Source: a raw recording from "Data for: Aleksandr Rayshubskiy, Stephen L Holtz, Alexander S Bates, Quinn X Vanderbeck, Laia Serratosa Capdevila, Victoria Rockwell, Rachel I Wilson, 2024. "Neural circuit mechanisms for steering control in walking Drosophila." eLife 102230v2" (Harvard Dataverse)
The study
The paper concerns neural circuits for steering in walking Drosophila. This deposit holds 177 two-photon imaging trials of the central complex, from four experimental and four control flies. Pump puffs (presumably ATP) were apparently meant to activate P-EN1 neurons through the ATP-gated channel P2X2; controls appear to lack the P-EN1 driver. All of this is inferred from file names.

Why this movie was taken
It is one routine trial (experimental fly 19, trial 5), not chosen for its content. The living fly is inferred to be tethered on a ball; walking is not shown. Top: green is inferred GCaMP6f (calcium) in E-PG compass neurons; magenta is the red detector, source unknown. Bottom: green dF/F of the same field, black-red-yellow-white for 0 to 2.6, relative to each pixel's 20th percentile. The neuropil is not named (possibly the ellipsoid body seen obliquely). 250 frames, 0.242 s each, cover 0 to 60.5 s. Inferred puffs: 3.4, 19.7, 26.8, 40.1 and 55.3 s. Each frame averages 3 volumes of 16 planes, so depths overlap; smoothed, with no motion correction, so brain movement can alter dF/F. Scale and orientation are unknown.

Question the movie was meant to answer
Does the calcium signal in the imaged neurons change over the trial, where and when, and is any change related to the puffs?

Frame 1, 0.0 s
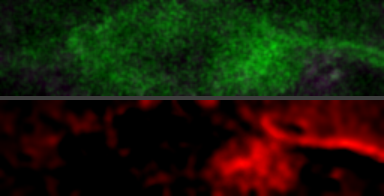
E-PG compass neurons, whose calcium GCaMP6f is inferred to report, normally encode the fly's heading. In other work, each E-PG neuron arborises in a wedge of the ring-shaped ellipsoid body and sends an axon to the protocerebral bridge. Recurrent excitation and broad inhibition confine activity to one "bump", and P-EN1 neurons, driven by turning signals, push it around the ring by exciting neighbouring E-PG wedges. Here, puffs of presumed ATP should open P2X2 channels in P-EN1 neurons, depolarise them, and force the bump to a new position without a real turn, so that the compass and steering disagree.

The first inferred puff is 3.4 s away, so this state is spontaneous. Labelled neurites fill two lobes around a dim centre, consistent with an ellipsoid body seen obliquely. Calcium is already uneven: one lobe is brighter and clearly above its own low baseline in dF/F, while most of the opposite lobe sits near baseline, as expected if a bump occupies that sector. A thin strand leading away from the active lobe is also raised. It could be an active neurite bundle, but its sharp, edge-following dF/F could equally come from a small brain shift, so the broad lobe is the safer evidence of activity.

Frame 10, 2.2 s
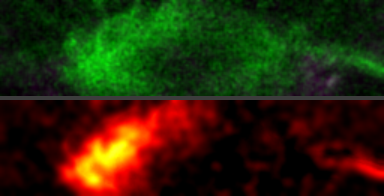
The E-PG population moves its activity to the opposite side of the ring before the first inferred puff, so this is the network's own dynamics, perhaps driven by a turn we cannot see. Calcium in the initially active lobe strengthens until about 0.7 s, then collapses. By 1.5 s only weak, scattered signal remains around the neuropil. At 1.9 s a broad arc on the opposite side rises, and by 2.2 s it has sharpened into a much stronger peak in that lobe, while the old lobe sits near baseline.

One peak fading before another grows suggests a jump, in which inhibition releases and a new sector wins through recurrent excitation. A rapid sweep along the arc, blurred by frame averaging and GCaMP kinetics, is also possible. Raw fluorescence rises across the whole lobe, too broadly for a small brain shift. The strand stays raised throughout but changes position, so it does not track the bump and remains suspect as movement.

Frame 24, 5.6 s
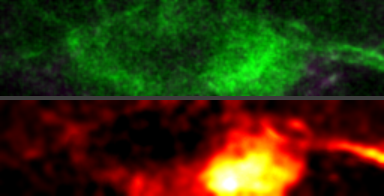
The E-PG bump travels around the ring, and after the inferred puff the population also becomes more active as a whole. By 2.7 s peak calcium has shifted from the lobe to one connecting arc, but by 3.4 s it is back in the lobe. It then passes to the opposite arc, spans both ends of that arc at 4.4 s, and by 5.6 s is concentrated in the lobe that was active at the start. Old sectors fall as neighbours rise, as expected when asymmetric P-EN input excites one flank while shared inhibition silences the rest.

The return to the lobe was already under way before the inferred puff at 3.4 s, so that step was not caused by it. The next step could be: the strand-side end of the cut-off arc switches on between 3.9 and 4.1 s, while the other end is still strong, and calcium summed over the visible ring rises by more than half within about a second. Presumed ATP acting on P-EN1 neurons could excite the E-PG wedges there; a real turn through the same sector could look similar.

The bump is weaker at 5.1 s on the arc that the field edge cuts off, so part of it may lie out of view. The earlier collapse at 1.5 s may likewise have been a sweep, making my "jump" less secure.

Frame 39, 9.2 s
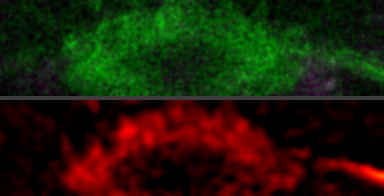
The E-PG population twice gathers a strong bump in the strand-side lobe and then settles into weak, widely spread activity. Calcium in that lobe peaks just after 5.6 s, at 5.8 s; by 6.3 s the peak sits higher in the lobe and extends into the upper arc, and by 6.8 s both lobes are only modestly raised. Both lobes strengthen together from 7.5 to 8.0 s. The strand-side lobe then wins: by 8.2 to 8.5 s it again holds a strong, compact bump while the other lobe falls to baseline, as expected when broad inhibition resolves competition between two sectors. The bump spreads along the upper arc at 8.7 s and fades by 9.2 s to a dim band around that arc and the opposite lobe.

In other work, bump amplitude varies with turning speed (PMC5440168), so reduced drive could explain the final dimming. Two lobes active together could also mark the ends of a bump on the cut-off arc, or a fast sweep blurred by averaging.

The strand shifts as activity alternates between arc and lobe ends, so brain movement probably contributes; my earlier "continuous" travel is less secure. It cannot easily explain the broad dimming. No puff is inferred here, but a lingering effect of the first remains possible.

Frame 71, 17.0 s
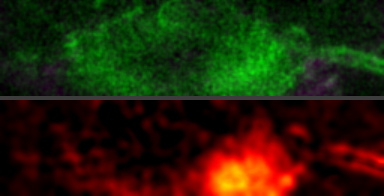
The E-PG network recovers a strong, compact bump and moves it repeatedly between the two sides of the ring, with no puff inferred since 3.4 s. From the dim band at 9.2 s, calcium gathers in the lobe away from the strand and its adjoining arc by 10.4 s. It is concentrated in the strand-side lobe at 11.9 s, is weak at 13.1 s, peaks strongly on the strand side at 14.3 s, is in the opposite lobe at 15.8 s and is back by 17.0 s. The losing lobe falls near baseline each time, as expected when broad inhibition permits one winner.

At 13.1 s the residual signal lies where both lobes meet the cut-off arc, so the bump was probably passing largely out of view. Direction elsewhere is unresolved. Turns are a plausible driver, but walking is not shown.

This spontaneous recovery weakens a lasting puff effect as the cause of the earlier dimming, and later puffs must be judged against these large unprompted swings. The strand is never fully dark, partly because movement raises its dF/F, but it tends to be brighter when the strand-side lobe wins. It could therefore include E-PG axons from nearby wedges, which in other work run to the bridge and gall (PMC5440168).

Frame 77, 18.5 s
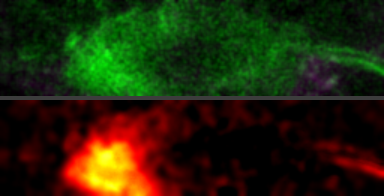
The E-PG bump crosses again from the strand-side lobe to the opposite lobe, about 1.2 s before the next inferred puff, so this is another unprompted shift. Calcium in the strand-side lobe falls by 17.3 s, and at 17.5 s both lobes are weak, with most signal toward the cut-off arc. By 18.0 s the peak lies where the opposite lobe meets that arc, and at 18.5 s a strong, compact bump fills the lobe while the strand-side lobe is near baseline. The upper arc, which the field shows almost whole, never carries a strong peak, so the bump probably travelled through the cut-off arc, as expected if P-EN input excites successive neighbouring wedges, although a jump remains possible.

From 17.7 to 18.2 s, sharp dF/F along the lobe margin and strand suggests brain movement, which weakens by 18.5 s. The lobe's sudden final gain may therefore include tissue returning to view, but its broad rise in raw fluorescence supports real E-PG activity.

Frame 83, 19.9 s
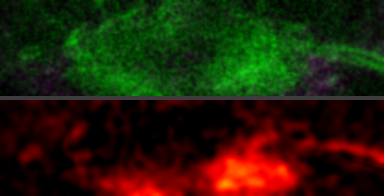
The E-PG bump reverses course and crosses back to the strand-side lobe, but the move starts before the inferred puff at 19.7 s. Calcium in the opposite lobe first strengthens to a peak at 18.7 s, and at 19.0 s it spreads into the upper arc. By 19.2 s this lobe has dropped sharply, and at 19.4 s its residual signal lies toward the cut-off arc while the strand-side lobe faintly rises. That lobe brightens further at 19.7 s and dominates by 19.9 s, with a weaker patch still at the other end of the cut-off arc. The bump therefore probably returned through that arc, mostly out of view, as neighbouring wedges were recruited and the old ones silenced.

Presumed ATP acting on P-EN1 neurons could have boosted the last step, but one frame after the puff cannot show that, and similar crossings occurred unprompted. Sharp strand dF/F at 19.2 s suggests brain movement, which may exaggerate the sudden drop, though the broad exchange in raw fluorescence supports a real shift.

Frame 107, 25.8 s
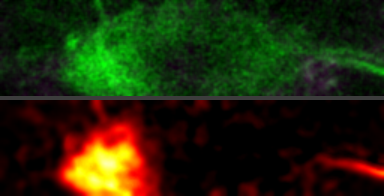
The E-PG population surges after the inferred 19.7 s puff, then the bump changes sides and settles. Calcium at the strand-side end of the cut-off arc climbs within about a second to the strongest peak so far, at 20.4 to 20.9 s, and calcium summed over the ring roughly doubles. The bump was already leaving the opposite lobe, so the puff did not start the move, but a gain this large and prompt fits ATP-driven P-EN1 neurons exciting those E-PG wedges. The same sector also lit up after the 3.4 s puff.

By 21.9 s the peak has moved up the lobe, with its flank reaching into the upper arc. Within about half a second it is replaced by activity in the opposite lobe, present from 22.4 s. The upper arc never carries a strong peak in between, so this may be a jump, with one sector losing and a distant one taking over, or a sweep too fast to follow.

From 22.4 to 25.8 s the bump stays in the opposite lobe, apart from a brief weakening near 24.1 s when the strand side is faintly active, and ends stronger. Recurrent excitation and inhibition probably hold it while turning drive is low. The strand fades at 23.8 s and sharpens at 24.8 s without the bump leaving the lobe, consistent with movement.

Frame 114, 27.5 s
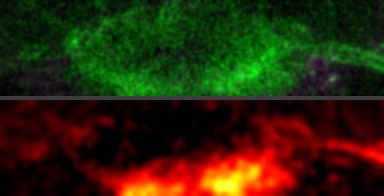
The E-PG bump leaves the sector it had held for about 4 s just as the 26.8 s puff is inferred, making this the best candidate so far for a puff-driven shift. Calcium is still strong in the lobe away from the strand at 26.7 s. By 27.0 s the outer lobe dims and the peak lies where the lobe meets the cut-off arc. At 27.2 s both ends of that arc are active, and by 27.5 s the strand-side end dominates. The upper arc stays near baseline, and calcium summed over the ring rises by more than half.

This is the third puff after which the strand-side end of the cut-off arc becomes strongly active within about a second. In other work each P-EN neuron links one bridge glomerulus to one ring sector (PMC5440168), so ATP reaching part of the bridge could excite a particular group of E-PG wedges, with inhibition silencing the old sector. Simply pushing the bump along one flank would give the same path from this starting point. The paired patches could be a bump sweeping past or a new peak competing with the old one.

A coincident turn remains possible. The strand shifts a little at 27.0 s, but the brain moves no more than usual here, so movement does not explain the broad raw exchange between lobes.

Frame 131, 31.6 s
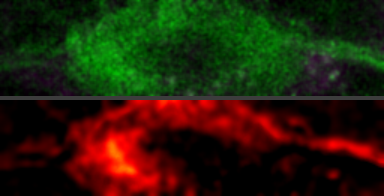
The E-PG bump completes nearly a full turn of the ring, returning to the sector it held before the 26.8 s puff about 5 s later. Calcium gathers into a very strong, compact peak in the strand-side lobe by 28.2 s, weakens there at 28.9 s, then passes into the upper arc by 29.6 s. It lingers on that arc through 30.9 s and is strongest in the opposite lobe at 31.6 s. Unlike the abrupt change of sides after the 19.7 s puff, every step is visible here, which supports neighbour-to-neighbour recruitment, probably by P-EN input, over a jump.

The first crossing was fast and the return slower. Presumed ATP may have driven the former, while later movement could reflect a real turn, perhaps restoring the original heading. Without walking data, a single spontaneous turn fits too.

Sharp dF/F along the arc's margin at 31.6 s suggests brain movement, so the arc's residual signal may be exaggerated, but the broad lobe exchange is not.

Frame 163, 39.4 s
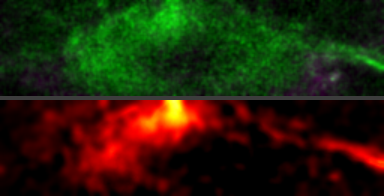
The E-PG bump makes another nearly complete turn in the same direction as after the 26.8 s puff, then backs up, with no new puff inferred. From the lobe away from the strand, calcium passes weakly along the cut-off arc at 32.8 s, gathers in the strand-side lobe by 34.0 s, peaks strongly on the upper arc near 35.0 s and reaches the original lobe by about 36 s, where it stays modest and spread into the arc through 38.1 s. This ordered path supports recruitment of successive neighbouring wedges, probably by turn-related P-EN input.

Direction of travel alone is therefore weak evidence for ATP-driven control of the compass. Strength differs, though: this unprompted crossing reaches only about a quarter of the calcium seen at the strand-side end of the cut-off arc after the 26.8 s puff, and takes over a second rather than about half a second.

By 39.4 s peak activity has moved back onto the upper arc, strong again, with the lobe still raised. A brief opposite turn could cause this. That arc's peak abuts the field edge, so brain movement may exaggerate its strength.

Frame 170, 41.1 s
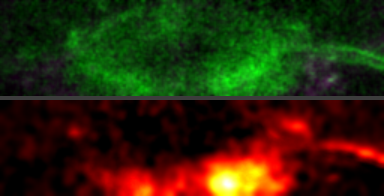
The E-PG bump drops to low amplitude, then re-forms strongly across the ring just after the inferred 40.1 s puff. Calcium on the upper arc fades from 39.6 s without building up anywhere else, so the bump was weakening rather than clearly moving when the puff came. At 40.3 s only a weak, broad signal remains in the lobe away from the strand and its arc. By 40.6 s calcium gathers where that lobe meets the cut-off arc, by 40.8 s both ends of that arc are strong with raised signal between them, and by 41.1 s the strand-side end dominates. Calcium summed over the ring rises about threefold in roughly half a second.

This is the fourth puff followed within about a second by strong activity at the same place, the strand-side end of the cut-off arc. Added excitation at a time when the network was quiet is hard to explain as an existing bump simply being carried round; it fits ATP-driven P-EN1 input recruiting a particular set of E-PG wedges. A vigorous real turn at that moment remains possible, but the unprompted crossing at 32.8 s was much weaker.

The brain hardly moves during the transfer itself, so movement does not account for it.

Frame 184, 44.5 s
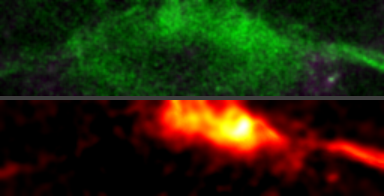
The E-PG bump reaches the strand-side lobe, stalls and weakens there, then continues around the ring. Calcium builds to a very strong, compact peak near the cut-off arc at 41.3 to 41.5 s, just over 1 s after the inferred puff. By 42.3 s it is weaker and smeared back along that arc. From 42.8 to 43.2 s it recovers higher in the lobe, and by 44.2 to 44.5 s it lies strongly along the upper arc and its strand-side shoulder, while the opposite lobe stays near baseline.

A strong peak, a dip about 2 s after the puff and slower onward travel also followed the 26.8 s puff. This fits a brief P-EN1 drive that ends as ATP clears, after which the ring's own excitation and inhibition rebuild the bump. The later travel could instead reflect a real turn; the unprompted rotation near 34 to 35 s took a similar path.

Some of the dip may be bump passing out of view or a depth shift, since the brain moves at about 41.3 s and the strand changes shape too, but the ordered wedge-to-wedge advance is hard to explain by movement.

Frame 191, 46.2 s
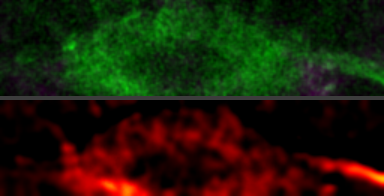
The E-PG bump reverses its course, weakens, and gives way to activity almost across the ring, about 5 to 6 s after the last inferred puff. From 44.5 to 45.2 s, calcium retreats from the far part of the upper arc and narrows onto the strand-side shoulder. By 45.7 s it is fading and reaches slightly into the strand-side lobe. At 45.9 s only broad, weak signal remains there, while a patch appears where the opposite lobe meets the cut-off arc, and by 46.2 s that patch is the strongest neuropil signal.

A turn in the other direction could carry the bump back through the strand-side lobe and the hidden arc. Yet that lobe never holds a strong peak, so a jump, with the old sector losing its hold and a distant one taking over, is at least as plausible.

Sharper signal on the strand and the opposite lobe's margin at 46.2 s suggests brain movement, which may exaggerate the new patch but not the broad loss from the upper arc.

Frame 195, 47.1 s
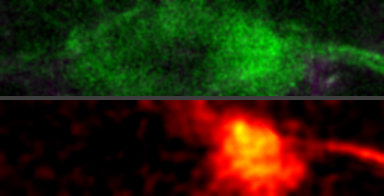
The E-PG bump forms again in the lobe away from the strand, then crosses rapidly through the cut-off arc to the strand-side lobe, about 6 to 7 s after the last inferred puff. By 46.4 s calcium has spread broadly through the lower part of the first lobe, so the patch at 46.2 s was real activity and not just brain movement. At 46.7 s that lobe fades, weak signal remains along the cut-off arc, and the strand-side end takes over. The new bump is strong by 46.9 s, and by 47.1 s its peak has climbed the lobe, with a weaker flank reaching the upper arc.

This ordered path fits successive wedge recruitment by P-EN input, probably during a turn. It matches the direction and roughly the speed of the crossings after the 26.8 and 40.1 s puffs, so neither feature identifies ATP-driven input. What differs is strength and place: this bump reaches only about half the calcium of those two at the strand-side end of the cut-off arc and is strongest higher in the lobe. The strand's shape changes at 46.7 s, suggesting a depth shift, but that cannot easily explain the broad raw exchange between lobes.

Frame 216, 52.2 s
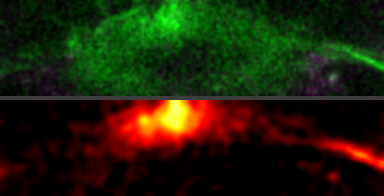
The E-PG bump moves quickly from the strand-side lobe into the upper arc, holds that sector at falling amplitude, then strengthens and moves on, all without a new puff. By 48.1 s calcium fills the arc and its strand-side shoulder very strongly, while the lobe below is near baseline. Activity weakens through 49.6 s, when it is faint and spread, and stays modest through 51.5 s without leaving the arc. By 52.2 s it has narrowed and intensified toward the opposite lobe, as the shoulder dims.

Keeping position while losing amplitude suggests that recurrent excitation preserves the heading estimate when drive is low, perhaps because the fly has paused. The later advance, probably P-EN driven, fits renewed turning.

Because this peak, dip and slower travel follow an unprompted crossing, my link between that sequence and ATP clearance is weaker. The arc meets the field edge and the strand sharpens at 52.2 s, so brain movement may affect amplitude, but not easily the exchange along the arc.

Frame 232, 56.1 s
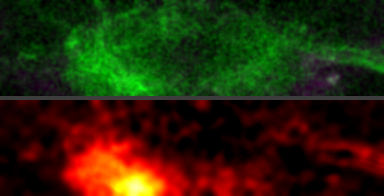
The E-PG bump rocks between the upper arc and the lobe away from the strand, then leaves the arc just after the inferred 55.3 s puff. Calcium slides toward that lobe at 53.0 s, snaps back to a very strong peak on the arc at 53.5 s, and spreads down into the lobe again by 54.9 s. At 55.4 s it is weaker and still mostly on the arc. By 56.1 s a strong bump fills the lower lobe toward the cut-off arc, the strand-side end of that arc is rising, and the upper arc is near baseline. Calcium summed over the ring is climbing.

The bump starts from a different sector than at the earlier puffs yet is again heading for the strand-side end of the cut-off arc. That could mean P-EN1 input pushes E-PG activity one way wherever it sits, or that it draws activity to one set of wedges; from this start both give the same path. The bump had already been probing this direction, so a real turn, spontaneous or startled by the puff, remains possible.

Brain movement near 53.7 and 55 s may distort amplitudes on the arc, which abuts the field edge. The brain is nearly still from 55.4 to 56.1 s, so movement does not explain the broad transfer after the puff.

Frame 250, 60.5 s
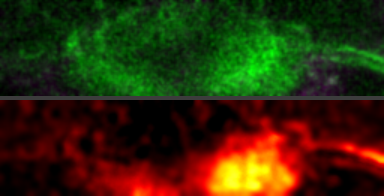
The E-PG bump completes the post-puff crossing, then reverses and crosses again, always by way of the cut-off arc. By 56.9 s, about 1.6 s after the inferred puff, very strong calcium fills the strand-side end of the arc and its lobe. At 57.6 s both ends of that arc are only moderately active. The bump re-forms in the opposite lobe by 58.3 s and climbs it by 59.0 s, then slides back toward the arc at 59.8 s and dominates the strand side at 60.5 s. The upper arc stays near baseline at these times, so this is rocking, not a full turn.

The first crossing fits P-EN1 drive. The reversal could be a corrective turn, or the ring's own dynamics once ATP clears. The second crossing, over 4 s after the puff, is unprompted and somewhat weaker. Sharp edges at 56.9 and 58.3 s suggest brain movement, which cannot easily explain the broad lobe exchange.

Overall, calcium moves clearly around the ring. Within about 1.5 s of all five puffs it becomes strong at the strand-side end of the cut-off arc and rises across the ring, less cleanly after the first. Unprompted crossings mostly give less, so a puff effect is likely, although timing and substance are inferred and walking is not shown.

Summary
E-PG neurons tile the ellipsoid body, presumably the oblique ring seen here. In other work, recurrent excitation and broad inhibition confine their activity to one bump, which P-EN input moves during turns. Here calcium is usually concentrated in one sector while others sit near baseline, and that sector moves throughout. The bump switched lobes before any puff (0 to 2.2 s), returned by 5.6 s, and alternated between lobes from 10 to 20 s. Nearly full turns ran through the cut-off arc, strand-side lobe and upper arc to the opposite lobe, ending near 31.6 and 36 s; the second was unprompted. Near 22.2 s the bump changed sides abruptly, path unresolved. After each inferred puff, total calcium rose and the strand-side end of the cut-off arc became strongly active. Weaker unprompted crossings occurred near 32.8, 46.7 and 60 s. Reversals came near 18, 45 and 58 s. Activity also weakened without a compact bump, as at 9.2 and 46.2 s, then re-formed, probably through recurrent excitation. The strand shifted with brain movement, but was also brighter when the strand-side lobe was active.

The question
The movie largely answers it. Calcium clearly changes, mainly by moving around the ring: strand-side lobe at 17.0 s, opposite lobe at 31.6 s, strand-side again at 60.5 s. A puff effect is likely. After all five puffs, calcium summed over the visible ring rose roughly 1.7- to 2.8-fold within about 1.5 s, and the strand-side end of the cut-off arc reached a dF/F of about 1.7 to 2.6, against 0.5 to 1.8 in unprompted visits. The first puff is the least clear, because the lobe was already brightening and both ends of the arc were active together; at 19.7 s the old lobe was already losing activity. Two other puffed trials of this fly repeat the pattern from varied starting sectors, sometimes against the usual direction of travel, whereas two control trials show no rise tied to puffs. So the puff probably excites one set of E-PG wedges, through P-EN1 neurons reached by ATP, rather than simply turning the bump one way. In other work, local stimulation of compass neurons makes the bump jump to the stimulated place (PMC9286743). The control movies are dimmer, puff times and substance are inferred, and walking is not shown, so a steering consequence cannot be judged. Brain movement affects amplitudes more than lobe exchanges, and was not unusually large after most puffs.

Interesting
1. After puffs the bump often crosses the cut-off arc in about half a second with both ends active (27.2, 40.8 s), but it lingers on the upper arc (29.6 to 30.9 s). A new peak may be competing with the old one. In another trial of this fly, a patch appears at the strand-side end while the upper-arc bump is still present, which favours this. I am fairly sure of the pattern, less sure that it applies to every puff. Faster imaging of the whole ring, divided into wedges, would test it.

2. From 48.1 to 51.5 s the upper-arc bump weakens without leaving. Bumps that fade while a fly stands can reappear in the same place (PMC5306390), so heading may be held while drive is low. I am fairly sure of the pattern, though depth shifts could exaggerate the dimming. Motion-corrected amplitude and walking speed would test it.

3. The first four puffs meet a bump in, or just leaving, the lobe away from the strand, so here a one-way push and a fixed target sector predict the same path. The other trials favour a fixed target, which might reflect where ATP reached the bridge. I am moderately sure. Moving the pipette along the bridge should move the target sector if this is right.

